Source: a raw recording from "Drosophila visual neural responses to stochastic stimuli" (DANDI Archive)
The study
The authors manipulate ion channel expression in single cell types of the fly motion-detection circuit and ask how the timing of excitatory and inhibitory inputs affects the speed tuning of the direction-selective T4 (light-edge) and T5 (dark-edge) cells. T4 is excited by Mi1 and Tm3 and inhibited by Mi4 and CT1.

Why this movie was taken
It is one of many recordings from manipulated and control flies, not chosen for what it shows. This living female overexpresses the potassium channel slowpoke in Mi1. The imaged T4 and T5 neurons carry GCaMP6f, brighter when calcium rises. Left: fluorescence, fixed contrast. Right: dF/F against each pixel's 25th percentile, -100% (black) to +590% (white). The clip covers 0 to 59.69 s, the first 780 of 12762 raw frames, 4 averaged per frame (about 0.31 s), assuming 13 Hz; the file's series header says 3 Hz. Visual stimuli were used, but what was shown in this clip is not stored. Frames appear already motion-corrected; 91 raw frames with large shifts were moved back, so black margins and jumps may be artefacts. Stripes or uniform flicker are probably stray stimulus light. Smoothed 1 px; scale and orientation unknown.

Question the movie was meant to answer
Does calcium in T4 and T5 neurons change during the visual session in this genotype, and if so where and when?

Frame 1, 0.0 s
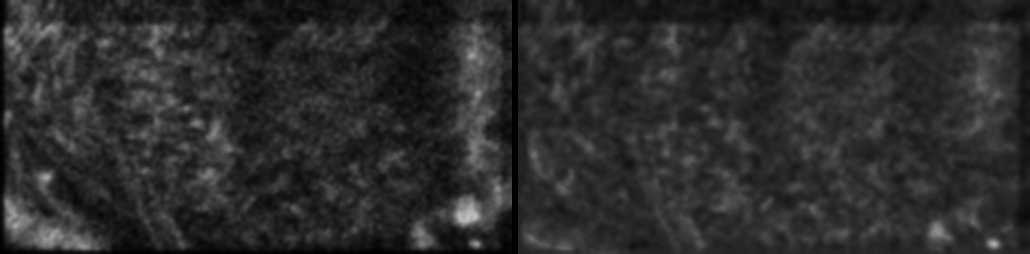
T4 and T5 neurons compute the direction of motion in the fly's optic lobe. T4 dendrites in the medulla read light edges and T5 dendrites in the lobula read dark edges, and both send axons to the lobula plate, where four layers each collect one preferred direction. A T4 cell fires best when excitation from Mi1 and Tm3 and inhibition from Mi4 and CT1 arrive in the right order. Slowpoke is a calcium-activated potassium channel, so extra copies in Mi1 should change how quickly Mi1 repolarises, and with it the timing of the excitation T4 receives. T5 does not take Mi1 input, so it is expected to be less directly affected.

At the start the neurons are near their resting calcium. GCaMP6f outlines a broad mesh of fine processes, a separate brighter strip of neuropil and a pair of thin, parallel lines that are probably a neurite bundle. A few compact bright bodies at the neuropil edge could be somata or thick neurites. The dF/F map is low and speckled, with only small patches modestly above baseline, so no population of terminals is clearly responding. Weak basal signals and photon noise cannot be separated in one frame, and T4 cannot be told from T5.

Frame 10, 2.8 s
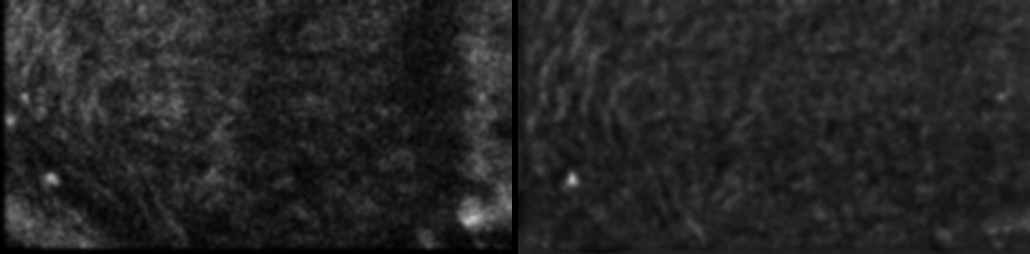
Most of the T4 and T5 arbor stays near resting calcium, with no layer-wide response that would suggest many cells are being driven together. The exception is one compact structure beside the neurite bundle, at the neuropil edge. It was faint at first, stands out by about 1.2 s and peaks near 2.2 to 2.5 s, while its neighbours stay low.

A rise of about a second confined to one small profile could be calcium entering a single swelling or neurite through voltage-gated channels. However, the tissue also shifts slightly sideways, so this profile may simply have moved into pixels that were dark before, or into focus. The curved dF/F ridges following nearby processes probably reflect that same movement. By 2.8 s the profile, the lower mesh and the bundle all look dimmer together. That half of the field loses about a fifth of its light relative to the other half within one frame, as expected when part of the averaged data is blank, so this dimming does not report falling calcium. Nothing here can yet be tied to slowpoke in Mi1.

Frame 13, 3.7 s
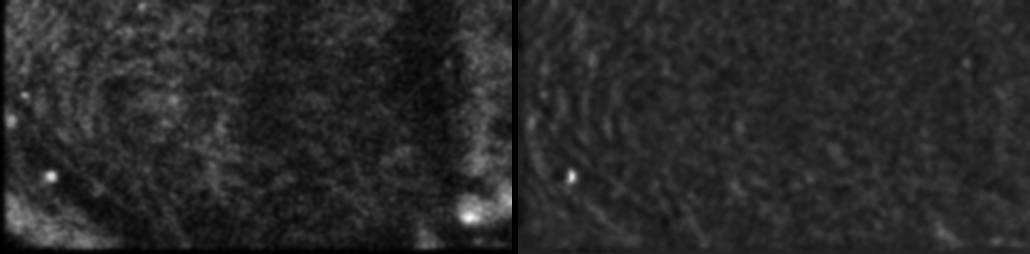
The T4 and T5 population still shows no coordinated calcium rise: most of the mesh and the separate neuropil strip remain close to baseline dF/F. The near-total loss of signal from half the field around 3.1 s, still partial at 3.4 s, is missing image data from motion correction, not silenced neurons, and calcium there cannot be read during that gap.

When the tissue is fully visible again, the compact profile beside the neurite bundle is still bright, a little below its level of 2.2 to 2.5 s. GCaMP6f normally fades within a second or so after a brief calcium pulse, so this profile either holds raised calcium, receives repeated entry, or has simply moved into view. The last remains likely, because the bright bodies and corner neuropil also brighten with little matching dF/F rise, while thin dF/F ridges trace tissue edges, as a position or focus shift would produce.

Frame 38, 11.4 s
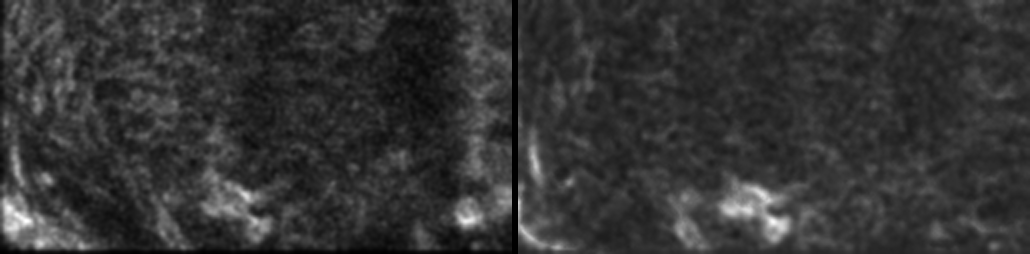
A local group of T4 or T5 processes has now brightened strongly, the first convincing calcium response. It appears at 11.1 s as a few profiles at the neuropil edge, well to one side of the bundle's outer end. By 11.4 s it is a branched patch that has advanced toward the bundle, whose adjacent end brightens with it. Movement does not explain this: the separate neuropil strip and the round body beside it keep their places and shapes.

A stimulus is probably driving it. From about 8 s even the dimmest tissue gains a faint glow, likely stray light as the screen brightens, and in five other flies of the study, including two genetic controls, a local response begins within about half a second of this one. The optic-lobe neuropils are retinotopic (PMC5435463), so a bright edge reaching a few columns would open voltage-gated calcium channels in just those cells. T4 responds to brightness increments and T5 to decrements (PMC4496578), so T4 is the likelier source.

The compact profile beside the bundle lost most of its dF/F by 4.9 s while remaining bright, which favours displacement there. The streak at the opposite tissue edge stays ambiguous.

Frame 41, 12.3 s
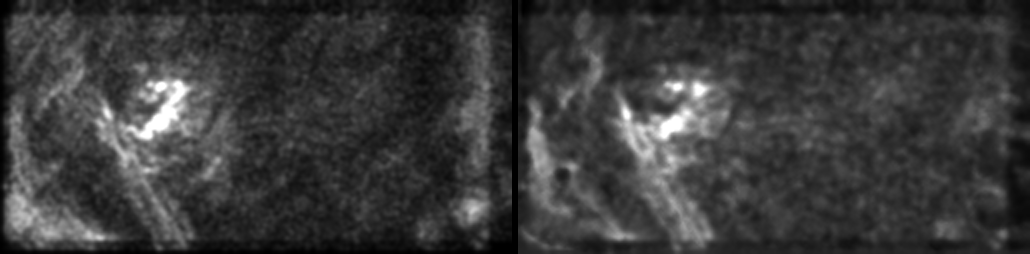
Activity in the T4 or T5 arbor now travels, with new processes brightening as those lit earlier fade. From 11.4 to 12.0 s the bright patch leaves the neuropil edge and reaches the neurite bundle, breaking into a ring of intense spots with fine branches. By 12.3 s a different, elongated group further along the bundle is brightest. Strands in the bundle light up in turn, first one, then two, then several, as if axons or neurites of successive cells were recruited.

A bright edge crossing neighbouring retinotopic columns would drive calcium entry in this order, each column clearing after the edge has passed. The separate strip hardly moves up to 12.0 s, and although the image jolts and blurs at 12.3 s, that shift is several times smaller than the distance the signal has covered. Each patch fades within about 0.6 s, quick for GCaMP6f but possible if calcium entry is brief. The "local group" at 11.4 s was thus only one stage of a moving signal.

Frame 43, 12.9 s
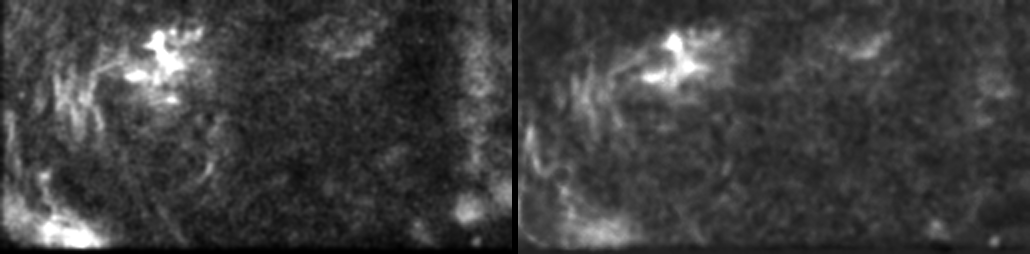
The calcium wave moves on past the bundle toward the far end of the neuropil. The bright cluster changes from an elongated group to compact lobes and then a branched form, each step further from the edge where it began, as successive T4 or T5 columns would be recruited. One bundle strand is still intense beside the cluster at 12.6 s. By 12.9 s the bundle has returned to about its resting glow, faint but present, which is what falling calcium should leave. Short, wavy processes light up beside the bundle's inner end at the same time.

A second, weaker patch appears deeper in the neuropil at the same level as the cluster. It may be another layer or compartment of cells seeing the same part of the visual field.

The tissue jolts by a small amount around 12.3 to 12.6 s, then the strip and its round body return to their earlier place and shape. The corner tissue does change, so some depth change there is possible, but it is too limited to account for the moving cluster.

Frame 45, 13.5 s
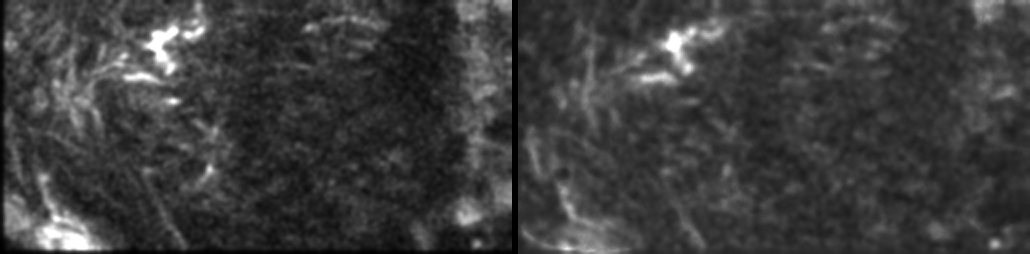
The calcium wave has reached the far end of the neuropil and stops advancing. The branched T4 or T5 arbor beyond the bundle's inner end stays in place from 12.9 to 13.5 s, after nearly two seconds of steady travel, and remains intensely bright in both fluorescence and dF/F. The edge of an active region, or of the imaged field, has probably been reached. Its halo fades and its lobes sharpen, which could reflect calcium falling first in fine branches or slightly steadier tissue.

The second patch deeper in the neuropil resolves from a cloud into thin, curved strands beside the arbor's level. Strands and arbor peak together near 13.2 s, then begin to fall, as two sets of processes sharing one retinotopic drive would. Long, faint neurites also become traceable, so sharper focus contributes to what is seen, though the strip and its round body keep their usual shape. The half-field darkening at 13.2 s is again missing data, since the same neurites return at 13.5 s.

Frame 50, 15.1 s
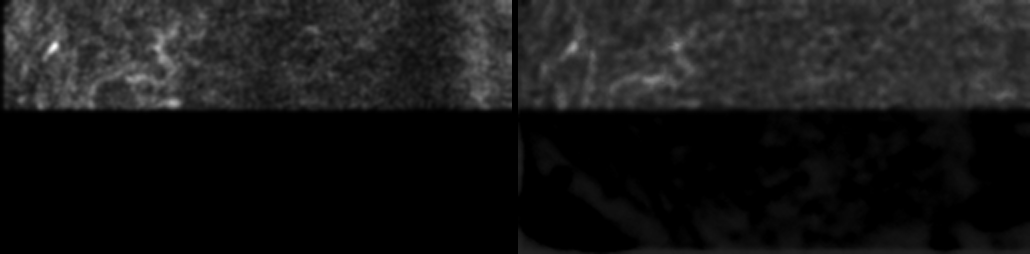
The bright T4 or T5 arbor at the far end of the neuropil is now losing its signal while keeping its place and branching pattern. Its lobes dim most clearly from 13.5 to 14.2 s, roughly halving, then more gradually, and by 15.1 s only thin branches with modest dF/F remain. The curved strands of the second patch fade over the same time. An in-place fade over about a second is what falling calcium would give, as pumps and exchangers clear it and GCaMP6f releases it. Together with the preceding sweep, this makes a real calcium transient the best reading.

Some change of depth remains possible at the margin. The process at the tissue corner loses its stalk while its rounded end persists, and neighbouring neurites change outline. The corner's dF/F falls too, by clearance or by movement. A compact profile at the neuropil edge is bright only at 15.1 s, too briefly to interpret. The blank half then is missing data, not silence.

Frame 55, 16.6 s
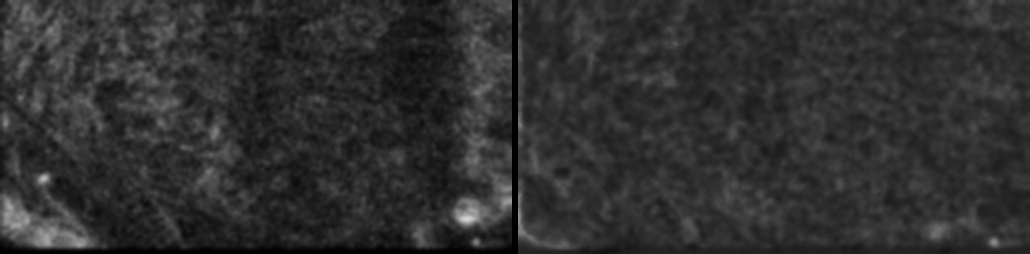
The T4 and T5 population is now close to resting calcium, and no new response replaces the fading arbor. With the whole field visible at 16.0 and 16.6 s, dF/F is low and nearly uniform, while GCaMP6f still outlines the mesh, the corner tissue and the separate neuropil strip. The stalked, round-ended process near the corner is bright again but shows little dF/F, so it is probably a strongly labelled neurite or soma rather than an active terminal. Its dimming at 16.3 s is not a calcium drop, because half the tissue darkens along a straight seam, as when blank data enter the average.

The arbor's thin branches are clearer at 15.7 and 16.3 s, when blank data are mixed in, than in the complete frames. Some of what I read at 15.1 s as the arbor's last remaining branches may therefore be tissue sampled at another position or depth, which weakens that part of the decay argument. The compact edge profile is gone by 15.4 s, so it gives no sustained response.

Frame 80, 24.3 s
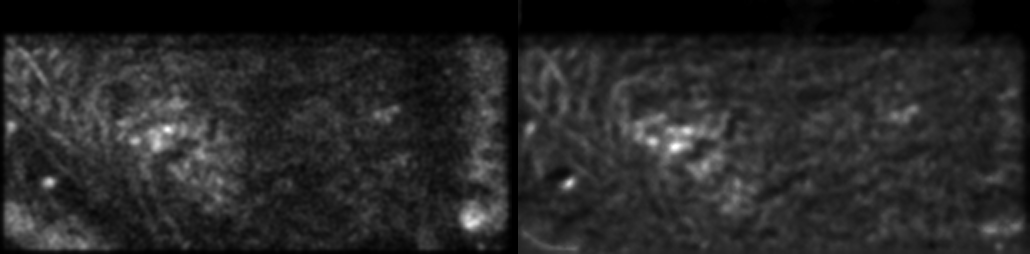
After about 6.5 s near resting calcium, the T4 and T5 arbor gives a second travelling response. It begins by 23.4 s as branched processes at the neuropil edge where the first episode began, becomes one intense star-shaped cluster at 23.7 s, then moves inward. By 24.3 s a few intense spots beside the bundle are brightest and the starting cluster has faded. The course is the same as in the first episode. A weaker patch across the neuropil advances in parallel, as a second layer or compartment sharing the same visual drive might.

Background light in the dimmest tissue, raised since the first episode, is now falling, and it falls together with a local response in five other flies of the study. A dark edge sweeping the same way as the earlier bright one would probably do this. Darkening edges excite T5 (PMC4496578), so T5 may carry more of this episode.

Large correction margins and the paired dark and bright mark at the small body show that the tissue shifts, but only slightly: the large round body stays nearly in place, so displacement cannot carry the signal across the neuropil.

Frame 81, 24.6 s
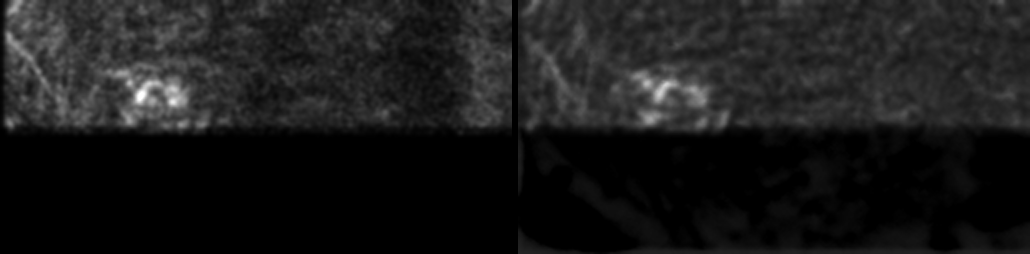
The calcium wave keeps moving inward, and different T4 or T5 profiles now carry it. The compact spots of 24.3 s have given way to a curved, arch-like process with several separate lobes, further from the starting edge and at lower peak dF/F. Fresh calcium entry in the next columns, with clearance in those just passed, continues the order seen since 23.4 s. So complete a change within 0.3 s is quick for GCaMP6f, and a small change of position may sharpen the contrast, since the correction margin has jumped from one side of the field to the other.

The second patch across the neuropil has faded although its place is still imaged, as would fit a response that is local and brief there too.

The blank half is missing data, not silence. It hides the large round body, most of the separate strip and the place where this episode began, so neither stability nor any lingering signal there can be checked in this frame.

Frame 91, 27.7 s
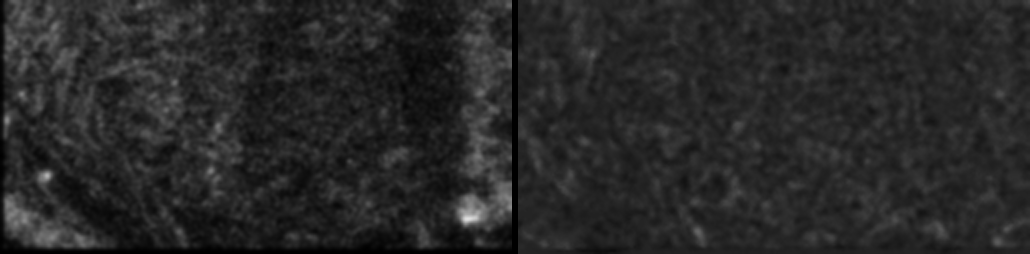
The second travelling response ends, and the T4 or T5 processes beside the bundle return to resting calcium. The lobed arch draws into a compact cluster that brightens again at 24.9 s, so calcium entry was still going on. It then fades nearly in place: dF/F there falls by almost half by 25.2 s and to about a third of its peak by 25.5 s, and is nearly flat by 26.8 s. Unlike the first wave, this one dies out partway along the neuropil instead of reaching its far end, although that region is still imaged. Fewer columns were perhaps driven strongly enough.

Such a fade fits calcium being cleared while GCaMP6f unbinds it, leaving weakly glowing processes in place. The dark round profile with a thin rim stays beside the dimming network from 25.2 s, though a small depth change is still possible.

At 27.7 s the full field is back, with the strip, mesh and neurites near baseline. The missing half cannot be judged before then.

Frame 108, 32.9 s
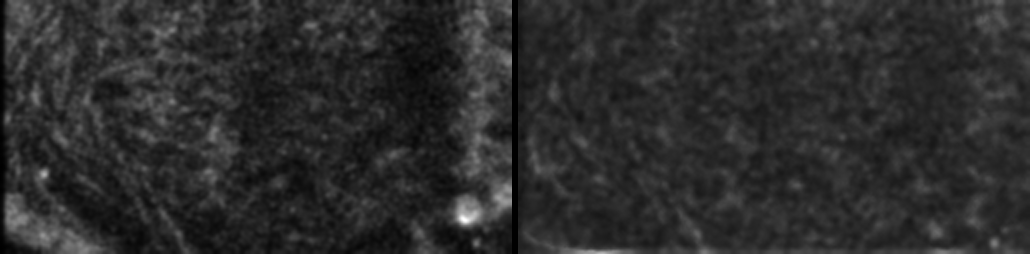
The T4 and T5 neurons stay near resting calcium throughout these five seconds. The mesh, neurite bundle and separate neuropil strip keep their places and GCaMP6f glow, and dF/F remains low and nearly uniform, with no cluster brightening like those after 11 s and 23 s. Background light in the dimmest tissue is also back to its low level, so the screen is probably dark with no edge crossing it. The cells then receive too little well-timed excitation to open many voltage-gated calcium channels. Without the stimulus record this stays an inference, and it cannot be linked to slowpoke in Mi1.

A curved neurite in the mesh and strands of the bundle fade at 31.1 s and sharpen again by 32.0 s. Their faint dF/F ridges are therefore probably small depth or position changes, and the thin dF/F line at the lower tissue border by 32.9 s is likely a correction-margin effect. Such slight movement gives only ridges and no travelling spots, which supports calcium as the source of both bright episodes.

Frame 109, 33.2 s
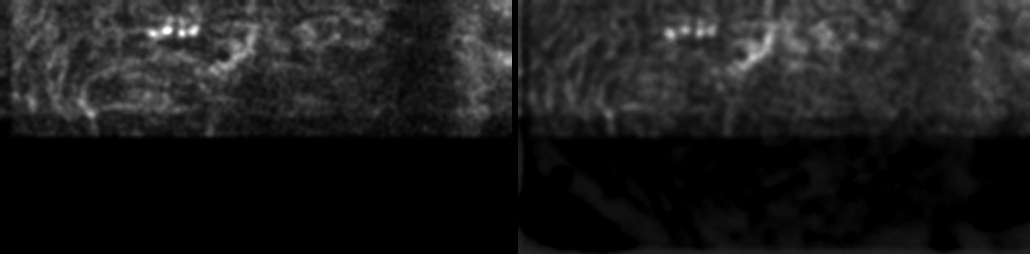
A third group of T4 or T5 processes brightens abruptly after about eight quiet seconds, and this time at the far end of the neuropil, where the first episode finished. Within 0.3 s a row of about four compact spots and a curved, branching process stand out in the mesh, in both fluorescence and dF/F, where little was visible before. GCaMP6f can rise this fast, so calcium is probably entering a string of varicosities or terminals in neighbouring columns, with the curved process a neurite of the same or another active cell. Background light is starting to rise again, and most other flies of the study also respond within about a second, so a bright edge entering from the opposite side is a likely drive, with T4 the likelier responder.

The blank half from motion correction shows that the tissue moves too, and the mesh is redrawn with sharper arcs. A broad rise in dF/F across the visible tissue could be weaker activity, scattered light or another depth. Displacement may alter which processes are in focus, but it would not be expected to strike all these flies together. Calcium in the missing half, including the round body near the strip, cannot be read.

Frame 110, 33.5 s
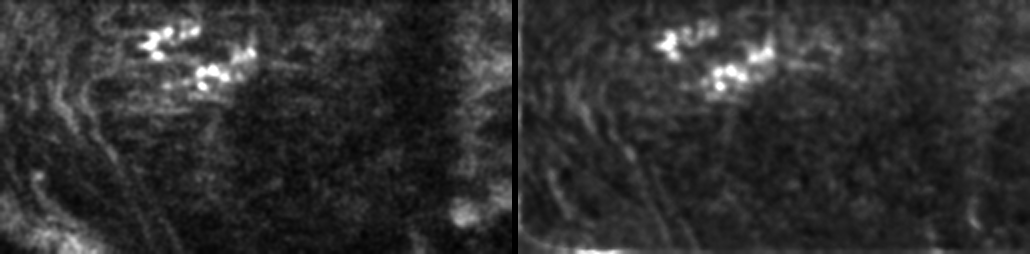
The third group of T4 or T5 processes is still brightening, and the signal now concentrates in swellings. The curved process keeps roughly its place beside the mesh but becomes beaded, with two intense spots along it and about four more at its lower end. In the neighbouring row, the first spot grows into a branched cluster while the others stay dimmer and look joined by a thin thread. Boutons along T4 and T5 axons would probably light up this way, as calcium enters through voltage-gated channels and GCaMP6f follows within a few hundred milliseconds.

The surrounding tissue also rises, from about 40% to 60% dF/F around the swellings, but the swellings climb roughly tenfold higher, so a general brightening cannot explain them. The broad rise may be weaker activity in neighbouring processes or scattered light. The bundle and the round body near the strip, visible again, carry thin dF/F ridges, so a small shift contributes, yet the round body keeps its place and shape.

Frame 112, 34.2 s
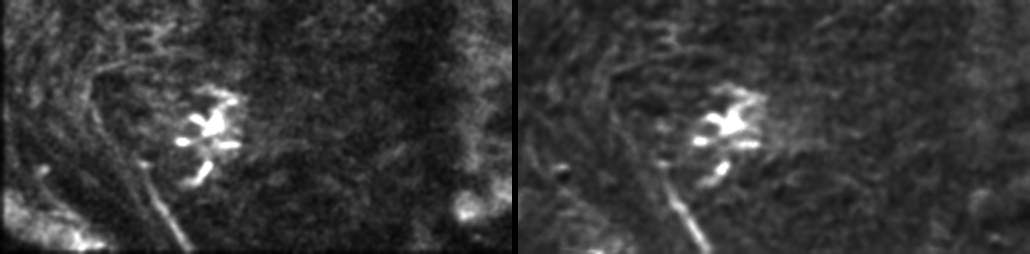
The calcium signal has moved on to different T4 or T5 processes, and one strand of the neurite bundle has joined it. By 33.8 s the beaded swellings fade to a dim haze while new lobes light up farther along the mesh, nearer the bundle. These lobes and a short oblique process then hold their places and intensify by 34.2 s, gaining branches, as the far segment of the strand brightens to more than twice its resting level. The separate strip, its round body and the corner process barely move, so a simple sideways shift fails; calcium entering successive retinotopic cells, and an active cell's neurite, would fit.

The signal runs opposite to the first two episodes: those entered at the edge beside the bundle's outer end and moved inward, while this one starts at the far end and comes back. An edge moving in the reverse direction would produce that order. A depth shift repeating itself would be expected to reveal the same processes, not reverse the sequence, so it explains this less well. A kinked neurite sharpens in the mesh, so slight depth change may still contribute.

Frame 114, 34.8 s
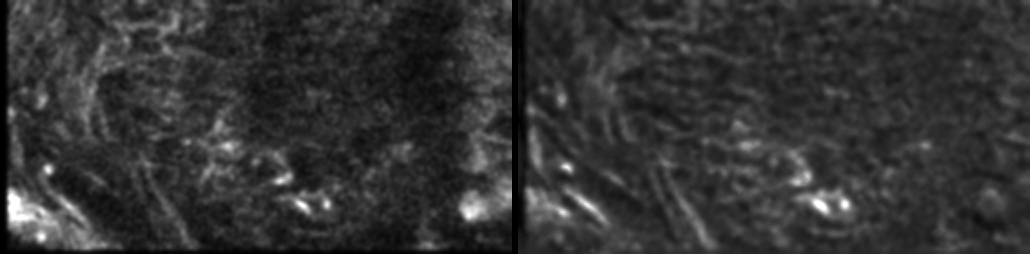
The calcium signal keeps stepping to new T4 or T5 processes, now away from the bundle and toward the edge where the first two episodes began. By 34.5 s the branched cluster has mostly collapsed to one intense spot, while a hooked profile lights up beyond it. By 34.8 s spot and hook have dimmed and a pair of spots farther on is brightest. The spot and hook remain visible as weaker forms in nearly the same places, and the bundle strand likewise loses its excess signal but keeps its outline. This is what falling calcium should leave behind.

The whole neuropil has thus been crossed in under two seconds, retracing the first episode backwards. Successive retinotopic cells excited by an edge moving the other way would probably produce this order, each rising and clearing within several hundred milliseconds. Arcs in the mesh and neurites near the corner sharpen with dF/F ridges, so some depth change is not excluded. However, the strip and its round body hardly move, so drift explains the local, stepwise sequence less well.

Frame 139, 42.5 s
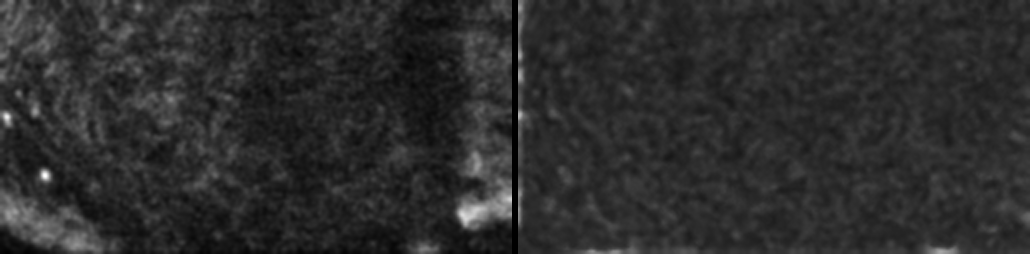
The third episode has ended, and the T4 and T5 neurons are back near resting calcium. By 36.0 s the paired spots, the hook and the excess signal in the bundle strand are gone, and no local group brightens in the moments seen up to 42.5 s. A fall within about 1.2 s suits calcium clearance and GCaMP6f unbinding. However, arcs in the mesh fade over the same interval and the bright stalk near the corner disappears, so a return to another depth probably contributes.

The quiet period offers a partial control. At 40.0 and 41.2 s the bundle and mesh sharpen again, yet they carry only weak dF/F ridges and no intense spots. A small depth shift therefore does not by itself recreate the response, which modestly favours calcium entry at 33 to 35 s. The corner stalk does not return, so the earlier depth was not fully revisited. The small round body stays bright throughout without its stalk, consistent with stable labelling rather than activity.

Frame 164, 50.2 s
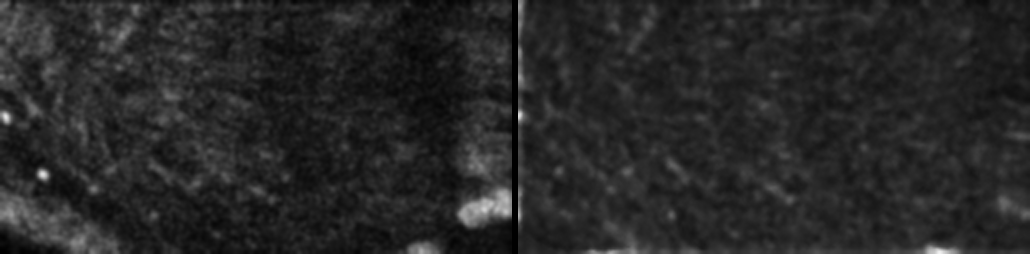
A fourth group of T4 or T5 processes brightens, travels and clears. At 45.2 s processes light up at the far end of the neuropil; by 45.8 s a lobed cluster and a beaded neurite nearer the bundle are brightest. By 46.5 s bundle-side neurites and a compact spot deeper in the mesh carry the signal, and by 47.1 s it lies in a cluster near the edge where the first two episodes began, as a straight neurite near the corner shines. A weaker patch across the neuropil advances alongside. This is the direction of the third episode. Calcium entering terminals and neurites of successive columns would fit.

Background light in other flies of the study falls during this episode as they respond too, so a dark edge is the likely drive and T5 may contribute most.

The small round body and both strips keep their places, with no blank half. By 47.7 s the signal is mostly gone, compatible with calcium clearance. However, the large round body changes outline from about 46.8 s and stays changed, and short oblique neurites persist to 50.2 s with weak dF/F, probably resting processes at a slightly new depth, so part of the fade may be anatomical. Episodes roughly 10 to 13 s apart suggest a recurring stimulus.

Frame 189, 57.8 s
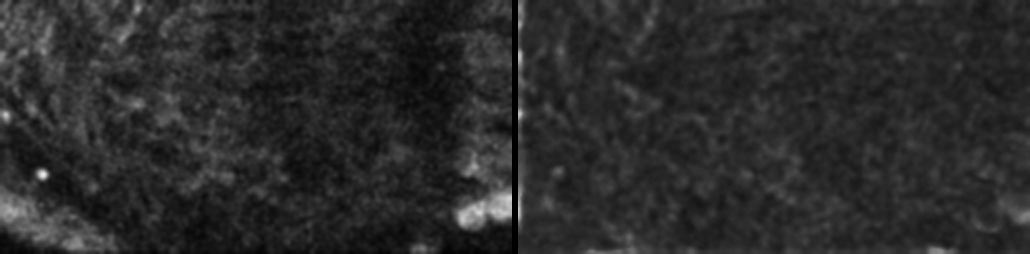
The T4 and T5 neurons stay near resting calcium for these seven and a half seconds: no cluster of swellings or bundle strand brightens in the sampled moments, and dF/F stays low across mesh and strips. A fifth episode might have begun by about now if the 10 to 13 s spacing were regular. None is seen by 57.8 s, so the recurrence I suggested is unconfirmed, although a brief response between samples could be missed.

The short oblique neurites left after the fourth episode weaken by 51.4 s, return faintly, then blend into the mesh, which supports small depth changes around resting processes over lingering calcium. Mesh arcs sharpen at 56.6 s with only weak ridges, again without intense spots. The large round body becomes more clearly divided from its neighbour and gains a thin dF/F rim, probably a slight displacement of steadily labelled tissue. Without a stimulus record, this quiet cannot be attributed to slowpoke in Mi1.

